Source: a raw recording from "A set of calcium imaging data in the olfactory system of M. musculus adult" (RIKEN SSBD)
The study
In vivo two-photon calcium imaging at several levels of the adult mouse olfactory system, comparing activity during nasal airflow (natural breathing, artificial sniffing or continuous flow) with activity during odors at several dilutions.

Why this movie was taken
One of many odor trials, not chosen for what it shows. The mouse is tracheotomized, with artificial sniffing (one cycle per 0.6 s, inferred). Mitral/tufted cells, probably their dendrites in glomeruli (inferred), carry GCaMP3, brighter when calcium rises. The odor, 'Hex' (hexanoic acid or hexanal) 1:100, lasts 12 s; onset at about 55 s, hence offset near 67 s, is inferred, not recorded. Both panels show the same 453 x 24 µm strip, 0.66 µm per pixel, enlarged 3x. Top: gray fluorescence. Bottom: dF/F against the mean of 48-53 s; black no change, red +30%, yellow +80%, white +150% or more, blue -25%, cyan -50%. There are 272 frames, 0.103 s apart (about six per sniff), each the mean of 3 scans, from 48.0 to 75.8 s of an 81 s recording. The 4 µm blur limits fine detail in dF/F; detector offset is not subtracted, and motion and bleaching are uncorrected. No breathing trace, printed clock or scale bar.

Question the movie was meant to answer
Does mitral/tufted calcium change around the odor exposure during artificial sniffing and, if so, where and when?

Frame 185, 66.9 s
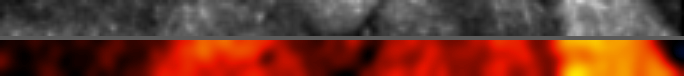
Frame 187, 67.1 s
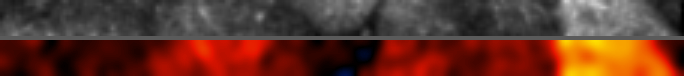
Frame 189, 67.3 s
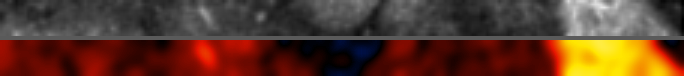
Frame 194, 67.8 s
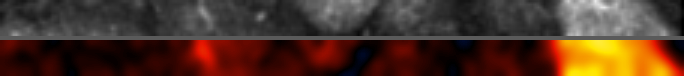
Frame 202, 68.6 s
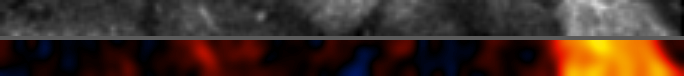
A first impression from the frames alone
Far-end mitral/tufted dendrites are excited when the odor response ends elsewhere, and keep the sniff rhythm while fading. Seen: from 66.9 s most of the strip falls smoothly, but this tuft rises from about 60% to 91% at 67.5 s, above the crests of its preceding five seconds or so. It then gives shrinking pulses about one sniff apart until about 73 s. The tuft had adapted steadily during the odor, so falling concentration seems to restore drive. Established: off-responses occur in mitral/tufted cells. Inference: recovery of sensory neurons from depolarization block or receptor antagonism as Hex dilutes, release from lateral inhibition, or trapped odor. Block fits the steady earlier decline particularly well, and it predicts that concentration decides whether the off-response appears.

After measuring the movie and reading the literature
One odor-responsive glomerulus surges when the odor stops
In one imaged strip of a mouse's smell center, one patch of output-neuron dendrites that had been fading during a 12-second odor became brighter again when its neighbors switched off, then faded over about five seconds with a sniff-timed ripple, in all four recordings; why is not known.

The tests that would settle the cause could not be run: no other Hex dilution, blank, odor trace, sensory-axon movie or block of inhibition was available. What follows is a well-repeated observation with an untested mechanism, from one tuft in one strip.

During a 12 s hexanoic acid or hexanal exposure, most of this strip of mitral/tufted dendrites responds, pulses with each artificial sniff and adapts. When the odor ends, the measured neighbors fall, mostly within a second. The far-end tuft rises again. In the main movie its sniff average goes from 49% to 78% and its crest reaches 91%, its highest in 5.3 s. It then declines over about 5 s, ending slightly below baseline.

This happens in 4 of 4 recordings, with maxima of 91, 88, 88 and 88%, each passing the late crests 0.41-0.51 s after the neighbors begin to fall. All 10 tiles across the tuft overshoot in 4 of 4; of 46 other tiles, at most 3 in any recording show a rise, small and at the near edge. Averaging, blur, drift, saturation or repeated frames cannot account for it, although out-of-focus light leaves the contributing cells uncertain.

In all four recordings the signal pauses for about 0.2 s at offset and then climbs where a trough was due. So the change occurs within a single sniff. For the next 2 s the sniff rhythm is about twice its pre-odor size. From 2 to 5 s it is only 1.0-1.3 times the pre-odor airflow rhythm. The 'shrinking pulses' are therefore real, but the later ones need no lingering odor.

I prefer residual odor acting on a glomerulus that full-strength odor had pushed past its optimum, at about 0.4, with sensory-neuron block at about 0.2. Against it: adaptation is not distinctive, the first sniff at onset shows no favorable low concentration, and the late rhythm is ordinary. Release from inhibition (0.3) and rebound within the bulb (0.15) remain open; the tuft did not rise as neighbors adapted, which weighs mildly against release. A valve surge is unlikely because the five other regions fall or stay level. A contaminant cannot be excluded.

Off-responses are known. The nearest paper opened, PMC3578271, found OFF responses in 2% of 91 responding glomerular regions; mitral cells show them occasionally (PMC4219419), and some units respond to concentration decrements (PMC6397952). What is left as new is one tuft with both a strong on-response and an offset rise above its own late crests, seen at sniff resolution. The source paper was not accessible and may plot it.

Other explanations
1. Release from inhibition (between or within glomeruli) plus residual odor or airflow drive; about 0.3. For: neighbors fall within 0-0.7 s as the tuft climbs. Against: as neighbors adapted during odor the tuft fell with them (cycle-mean r 0.94-0.99; shared adaptation could hide release). Untested: no block of inhibition.

2. Rebound or prolonged excitation inside the bulb, without residual odor; about 0.15. For: mitral off-responses are known; the late rhythm is hardly larger than airflow alone gives. Against: rhythm is doubled in the first 2 s, though heightened excitability could amplify airflow drive.

3. Contaminant or solvent in post-odor air exciting this glomerulus; about 0.06. Fits specificity and repeatability; no blank available.

4. Concentration surge at valve closure; about 0.03. Against: the five other ROIs fall or stay level (-0.57 to +0.01 relative to late crests, 4 trials), including an equally strong responder.

5. Receptor antagonism by Hex or an impurity: a variant of past-optimum, about 0.05 within it; mixture antagonism is documented (PMC7335155).

6. Imaging, display or averaging artefact; below 0.01. Three-scan averaging (0.103 s) and smoothing spread signal but cannot create a 0.7-2 s rise confined to one tuft; it is present in the gray panel without the 4 µm dF/F blur. Out-of-focus signal could mix layers, so which cells contribute is uncertain.

7. Changed sniffing; below 0.02. Fitted period 0.594-0.595 s in all four; the centre tuft keeps pulsing.

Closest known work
Nearest: PMC3578271 (opened in part). Juxtaglomerular OFF responses track odor offset at different durations; 3% of responding cells and 2% of 91 responding glomerular regions were OFF. Same: glomerulus-scale calcium rise at offset. Differs: OFF is a separate class, not a rise on top of a strong ON; no sniff-resolved course in the passages read.

PMC4219419 (opened in part): occasional mitral off-responses, none in almost 1000 tufted-cell-odor pairs. Same cell family; somata, not dendritic tufts at sniff resolution.

PMC6397952 (opened in part): a subset of mitral/tufted units respond to concentration decrements between sniffs. Same: excitation by falling concentration. Differs: spikes, no glomerular tuft imaging.

PMC3610170 (opened in part): apparent offset responses in awake mice come from sniff bursts. Differs: sniffing is fixed here.

PMC8059884 (opened in part): glutamate drive can outlast odor; hexanoic acid gives a facilitating example. No offset overshoot in the passages read.

PMC7198493 and PMC7335155, opened in part: mechanism only. PMC4585128 (opened in part; abstract): glomerular habituation reflects reduced sensory input; no offset result read.

Opened, nothing relevant in passages read: PMC9352350, PMC4672005, PMC5719977, PMC5517565, PMC8275716, PMC8127944.

Left as new: an ON response whose offset rise exceeds its own late-odor crests, in one mitral/tufted tuft, followed sniff by sniff.

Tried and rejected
Motion jump, repeated frames, saturation, color scale: rejected. 

Distinctive adaptation as support for block: rejected. 

Late pulses as evidence of lingering odor: rejected after rechecking; at 2-5 s the amplitude is 1.0-1.3 times pre-odor, and below pre-odor after 5 s. My earlier statement that rhythm stays above baseline for about 5 s was too strong. 

'No other region overshoots in any trial': narrowed. The left ROI is +0.01 in trial 4, and up to 3 of 46 outside tiles show small cycle-mean rises at the near edge. 

Offset versus onset timing: not separable, since duration is always 12.0-12.1 s. 

Far tuft matching its strongest neighbor early on: true in trials 1-3 (0.99, 0.97, 0.91 against 0.95, 1.06, 0.99), lower in trial 4 (0.80 against 1.00). 

Thin process at px 195-212: slower fall only. Centre tuft's later mean of 0.06, 0.20, 0.22, 0.26 at 69-75 s: noted, not pursued.

